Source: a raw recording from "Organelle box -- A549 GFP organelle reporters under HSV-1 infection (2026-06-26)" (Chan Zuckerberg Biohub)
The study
Live A549 human lung adenocarcinoma cells, each well carrying one GFP-tagged organelle marker, are left uninfected or given mCherry-tagged herpes simplex virus 1 (HSV-1) at MOI 3, and imaged on a spinning-disk confocal.

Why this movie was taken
It is one of 32 infected fields (wells B4 and C4) filmed with this marker, alongside 9 uninfected fields (well A4); it was not chosen for what it shows and may be uneventful. Top left: GFP-tagged ACTB, a marker for the actin cytoskeleton, as a maximum projection that may not span the cells' whole depth. Top right: label-free phase, one plane, reconstructed from brightfield. Bottom left: the virus's mCherry, which fills infected cells, one plane. Bottom right: Hoechst (DNA), one plane. Seven frames, at 0, 3, 6, 9, 12, 15 and 18 h after virus was added; 0.352 µm per pixel. Cells can move, divide or detach unseen between frames. Fluorescence is shown at reduced size, with gamma 0.7 and fixed contrast, and the brightest parts can saturate. Bleaching, drift and focus are not corrected. Fields of one well may overlap and are not independent replicates.

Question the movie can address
Do the actin reporter, cell shape, viral mCherry signal and DNA stain change over 18 h after virus is added, and if so when and in which cells?

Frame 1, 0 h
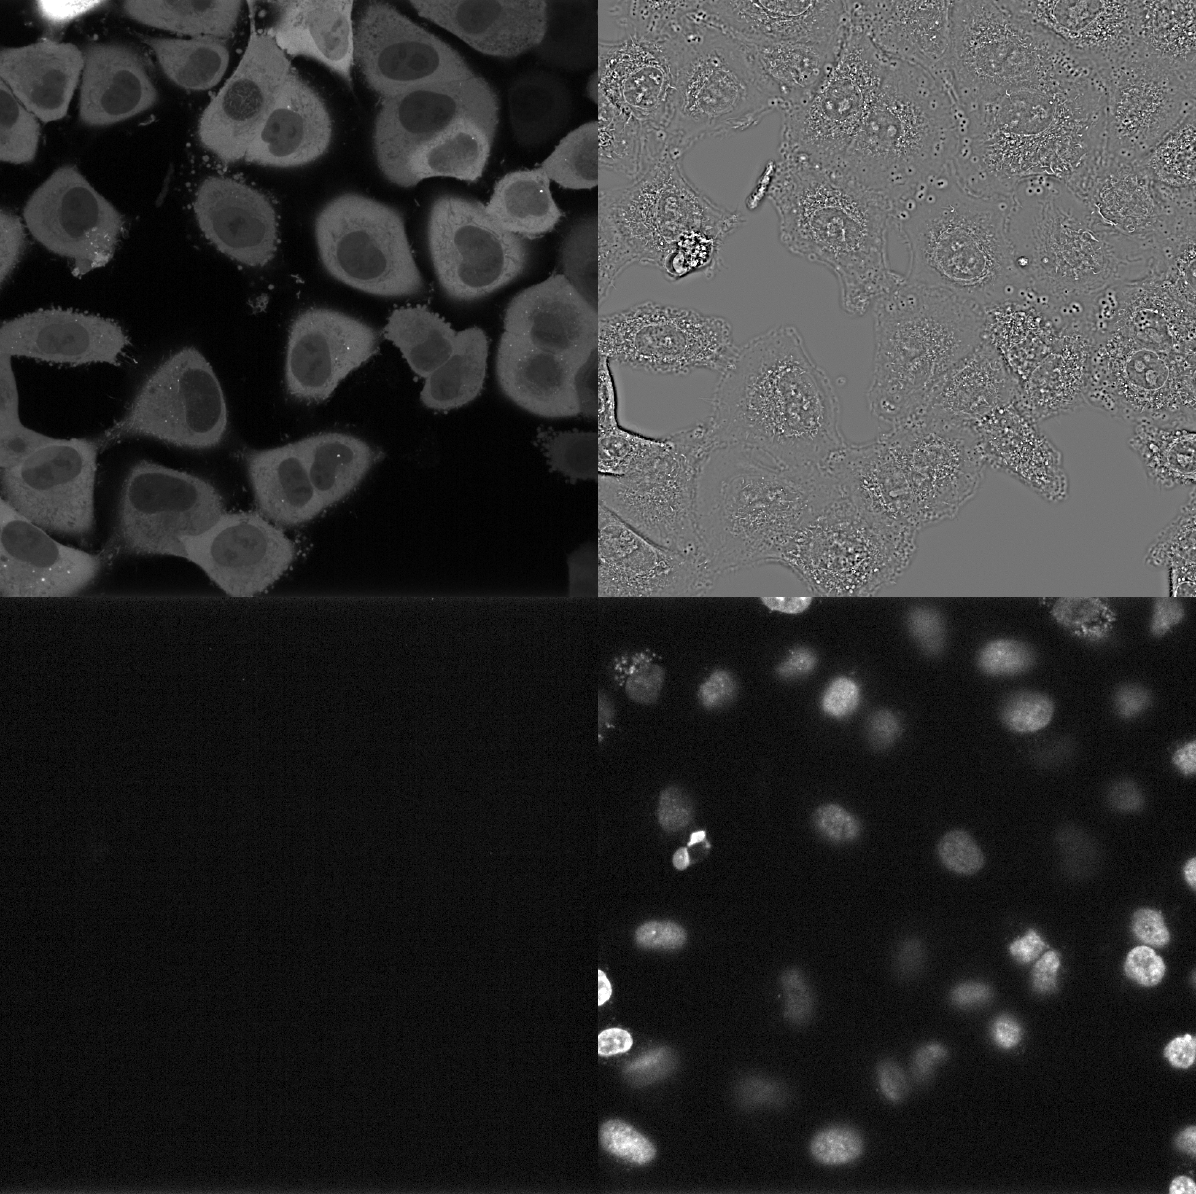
These A549 cells are epithelial lung tumour cells whose shape rests on actin cycling between soluble monomers and filaments: branched networks push out lamellae, bundles form spikes, and contractile fibres anchor the cell to its substrate. Here the ACTB reporter is mostly diffuse in the cytoplasm and weaker in nuclei, with nucleoli darker still. Much of it is therefore probably unassembled, with monomer kept low in nuclei by export, as known from other cells. Filaments show mainly as short spikes and dots along some margins. Phase reveals thin lamellae reaching beyond the GFP-bright cell bodies, so basal filaments may lie outside the projected depth.

HSV-1 delivers its DNA to the nucleus, where it transcribes and replicates; in other work it also rearranges actin and host chromatin and rounds cells up. The experiment asks whether and when that happens here, with mCherry reporting viral gene expression.

At 0 h the mCherry channel is at background, as expected before new viral protein is made, so it cannot yet say which cells carry virus. Cells are spread in a subconfluent sheet with oval, textured Hoechst-stained nuclei. One refractile, granular body with condensed DNA fragments, beside a spread cell, is probably a cell that died before infection could have acted.

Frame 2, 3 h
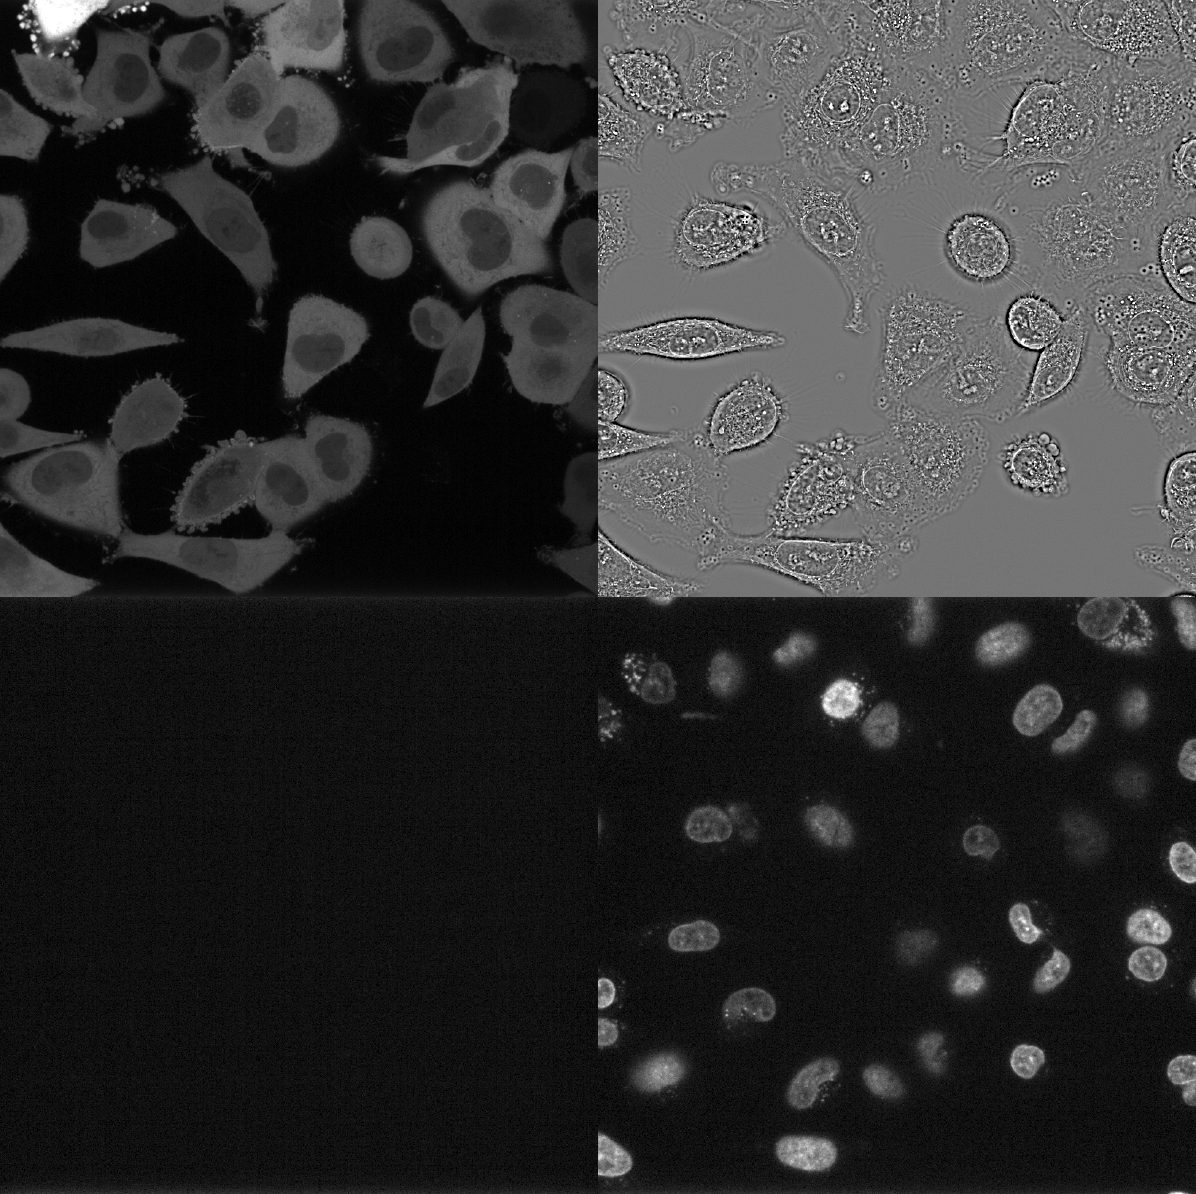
Many cells are pulling in their lamellae and losing spread area, which implies that contractile actomyosin is now outpacing protrusion and adhesion. Several become spindles, one central cell rounds up, and margins carry fine spikes (filopodia or retraction fibres) and, in some cells, blebs, where pressure pushes weakly anchored membrane off the actin cortex. Larger clusters stay spread, so the response is uneven. The rounded cell keeps a compact, intact nucleus, which argues against mitosis. ACTB remains mostly diffuse, with no obvious new fibres.

Viral mCherry is still at background. In two uninfected fields filmed the same way, cells spread further over these 3 h, so light or imaging alone is an unlikely cause. Virus entry or early viral proteins could drive contraction before detectable reporter, though something else in the inoculum is not excluded.

Some nuclei look smaller, with a sharper Hoechst rim, perhaps partly because rounding shifts them relative to the focal plane. One blebbing cell lacks ACTB signal, so not all cells visibly express the reporter. The dead cell's bright DNA fragments have faded beside its neighbour, possibly engulfed.

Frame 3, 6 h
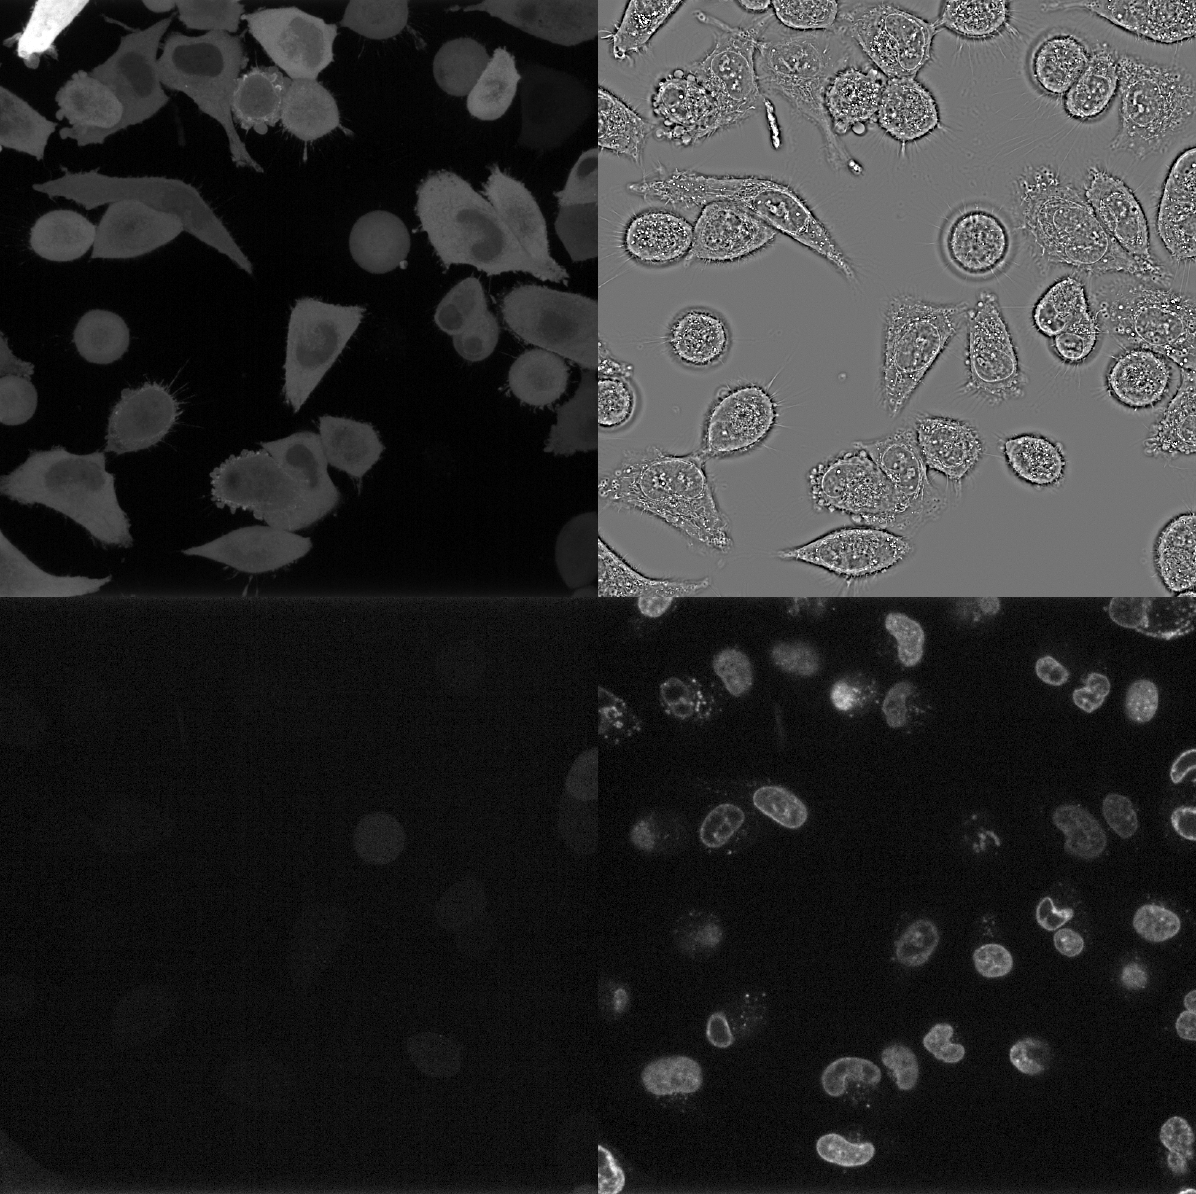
Infection has now reached detectable viral gene expression. Faint mCherry fills the central rounded cell, cells at the right edge and several others. One positive cell lacks visible ACTB-GFP, while the brightest GFP cell shows no clear mCherry, so GFP bleed-through is unlikely to explain this.

Some nuclei have changed from textured to hollow, with Hoechst confined to a rim, including in mCherry-positive cells at the right edge. In other work, growing HSV-1 replication compartments push host chromatin outward this way [PMC6832731], so viral DNA replication has probably begun here. The central cell shows only irregular DNA strands with no nuclear outline: condensed mitotic chromosomes and marginated chromatin cut by a single plane are both possible, and the strands are dimmer than mitotic chromosomes in uninfected fields.

Retraction has spread: more cells are round or spindle-shaped, with spikes probably anchoring shrinking margins. The ACTB-negative cell has lost its blebs, so blebbing can reverse. Uninfected cells kept spreading instead, which strengthens the viral explanation for contraction, but some rounded cells show no clear reporter. ACTB still shows no obvious new fibres.

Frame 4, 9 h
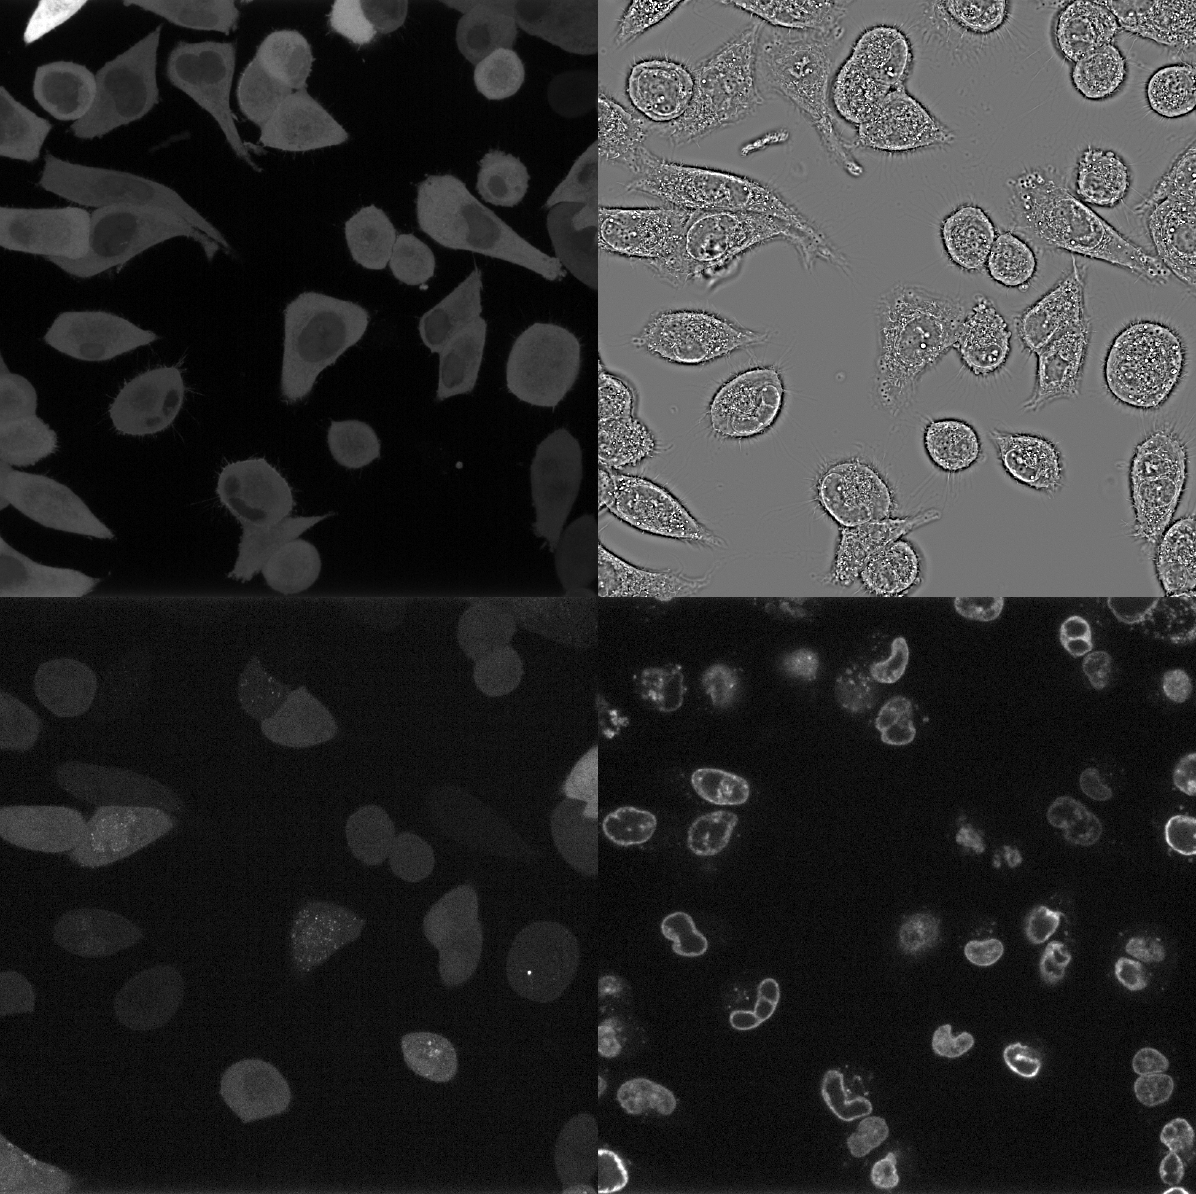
Viral gene expression is now broader and stronger: mCherry is clear at about two thirds of nuclei, is brightest at the right edge, and forms puncta in a few cells, whose identity (aggregates or vesicles) is unclear. More nuclei are hollow. One spindle cell and the spiky oval cell keep Hoechst only as a rim, in the latter divided into three lobes, with ACTB low in the same region. Probably, expanding viral replication compartments are pushing chromatin to the nuclear edge. The triangular cell has mCherry while still spread and without a clear rim, so these changes are not tightly coupled.

Contraction is not one-way: apparently the same cells that were round have elongated again while mCherry-positive, and blebbed margins have smoothed. ACTB still shows no obvious new fibres.

Two cells have changed number. The central round cell has been replaced by two smaller cells of equal mCherry with irregular DNA clumps, so its strands were probably mitotic chromosomes. In other work, cells expressing the viral protein ICP0 before mitosis stall, then divide without segregating chromosomes [PMC3447814]. Conversely, a round cell and its spread neighbour at the right, clearly separate at 6 h, are now one round body with two nuclei: fusion, overlap or a still-connected pair drawing together.

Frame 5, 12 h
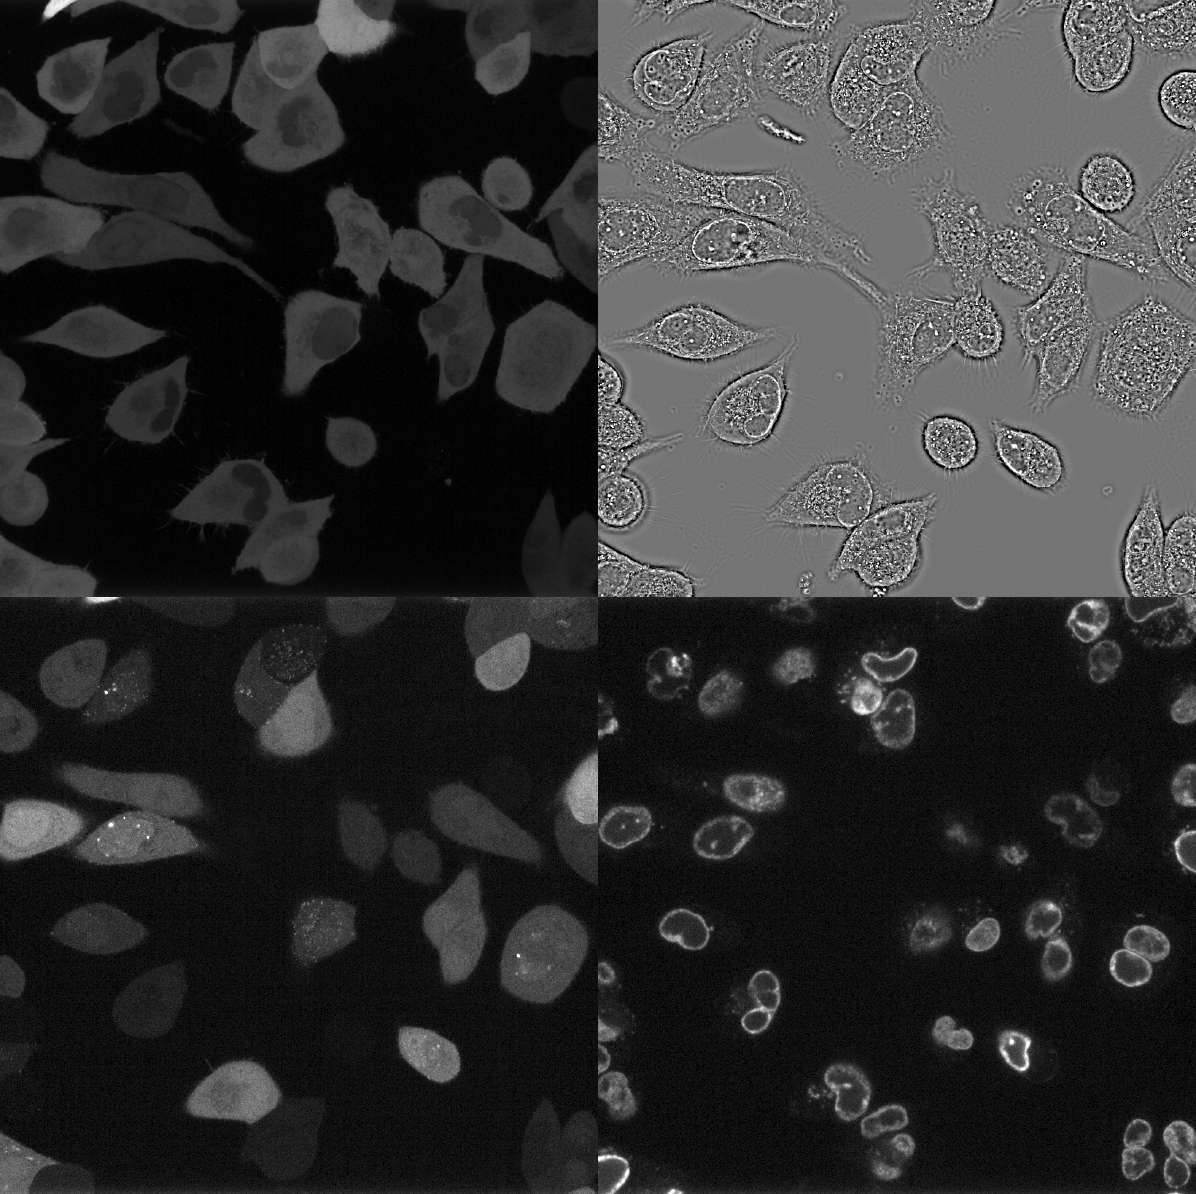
Viral expression keeps rising: mCherry is higher in most positive cells and now fills the elongated cell just right of the daughter pair, which was barely above background at 9 h. In the left cluster, one cell's many fine puncta have given way to fewer, brighter ones over its nucleus, where diffuse reporter is also raised, which suggests that viral protein is collecting there.

Nuclear remodelling follows its own schedule. The large cell at the right has gone from one textured and one partly hollow nucleus to two hollow ones, probably as viral replication compartments displace chromatin, while the spiky oval cell remains hollow and multilobed with only weak mCherry. Reporter brightness is therefore a poor guide to infection stage.

Meanwhile, that large cell has flattened from round to polygonal, and both daughters have respread with ragged margins, so adhesion and actin-driven protrusion still work in infected cells. Conversely, a small cell stays round with almost no mCherry, so rounding does not require detectable reporter. ACTB stays mostly diffuse, excluded from the hollow nuclear lobes, without obvious new fibres.

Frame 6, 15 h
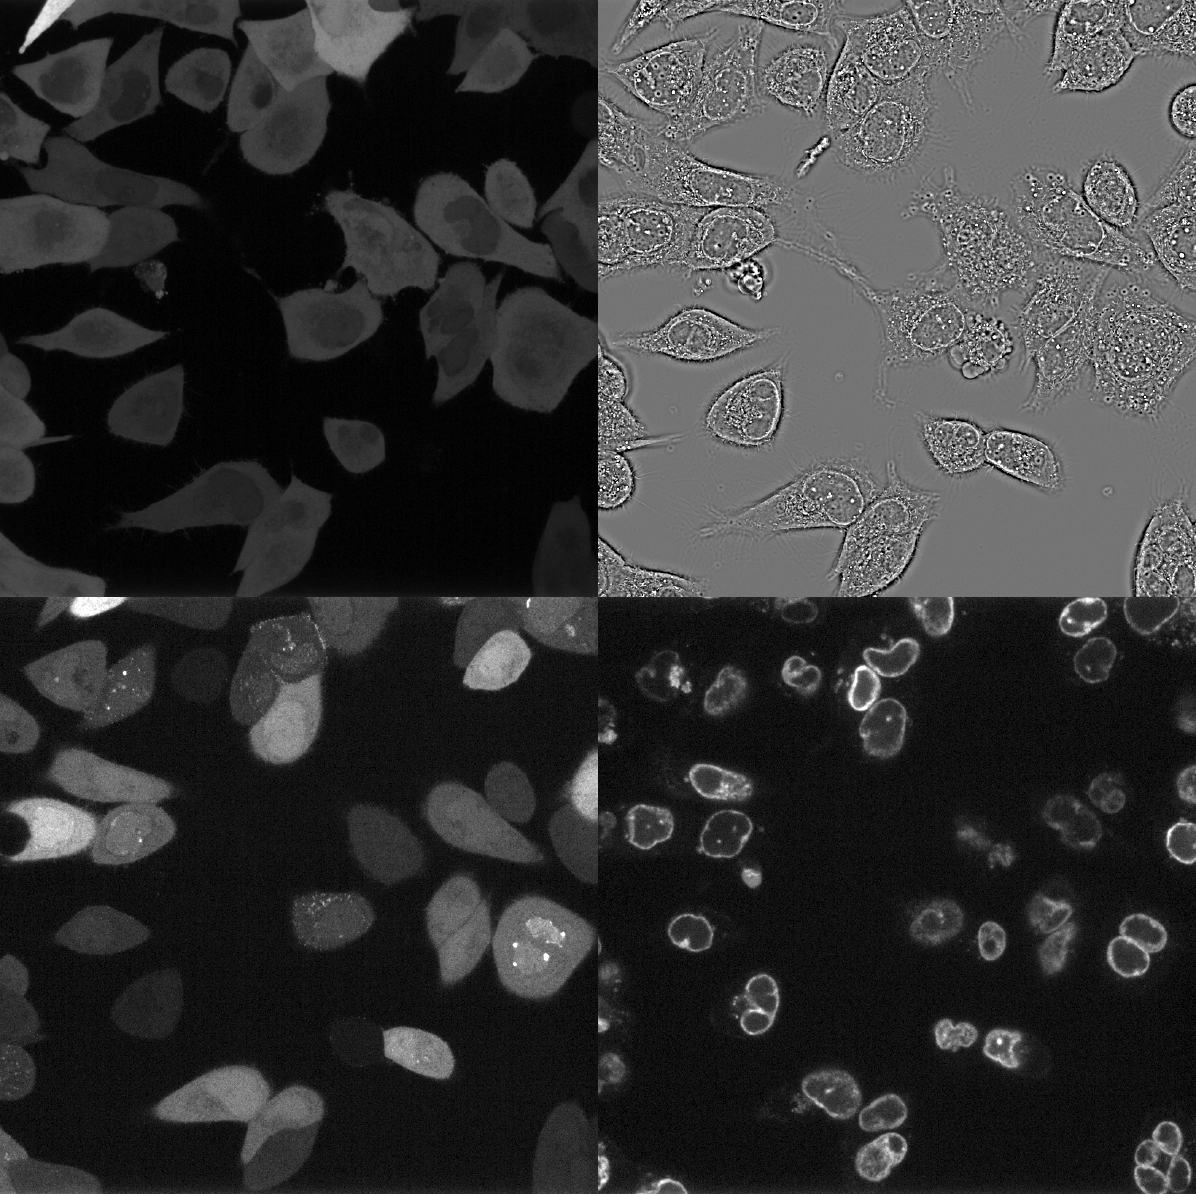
Infected cells are regaining adhesion more than they are collapsing, while viral expression and chromatin margination continue. Recovery is partial: ACTB-marked cells still cover clearly less ground than at 0 h. The small round cell has spread into a teardrop and gained faint mCherry, so it may be a slow infection. The spiky oval cell has lost most of its spikes.

The two "daughters" now form one broad, ragged-edged cell containing two irregular DNA masses close together. Cytokinesis may have failed and the furrow regressed, although virus-induced fusion or unseen overlap remains possible.

mCherry puncta have clustered beside the nucleus in the triangular cell and along margins in the upper cluster, favouring moving vesicles, though not proving them. In the large binucleate cell, mCherry now exceeds the cytoplasm in both hollow nuclei, as a bright patch in one and a weaker haze with discrete spots at the other, so viral protein is probably accumulating inside.

Damage is local: an ACTB-negative cell without clear mCherry blebs extensively, whether dying or not. A left-cluster spindle has retracted its ACTB-filled tail, and beside it lies a granular body with condensed DNA, possibly expelled engulfed debris. ACTB still shows no obvious new fibres.

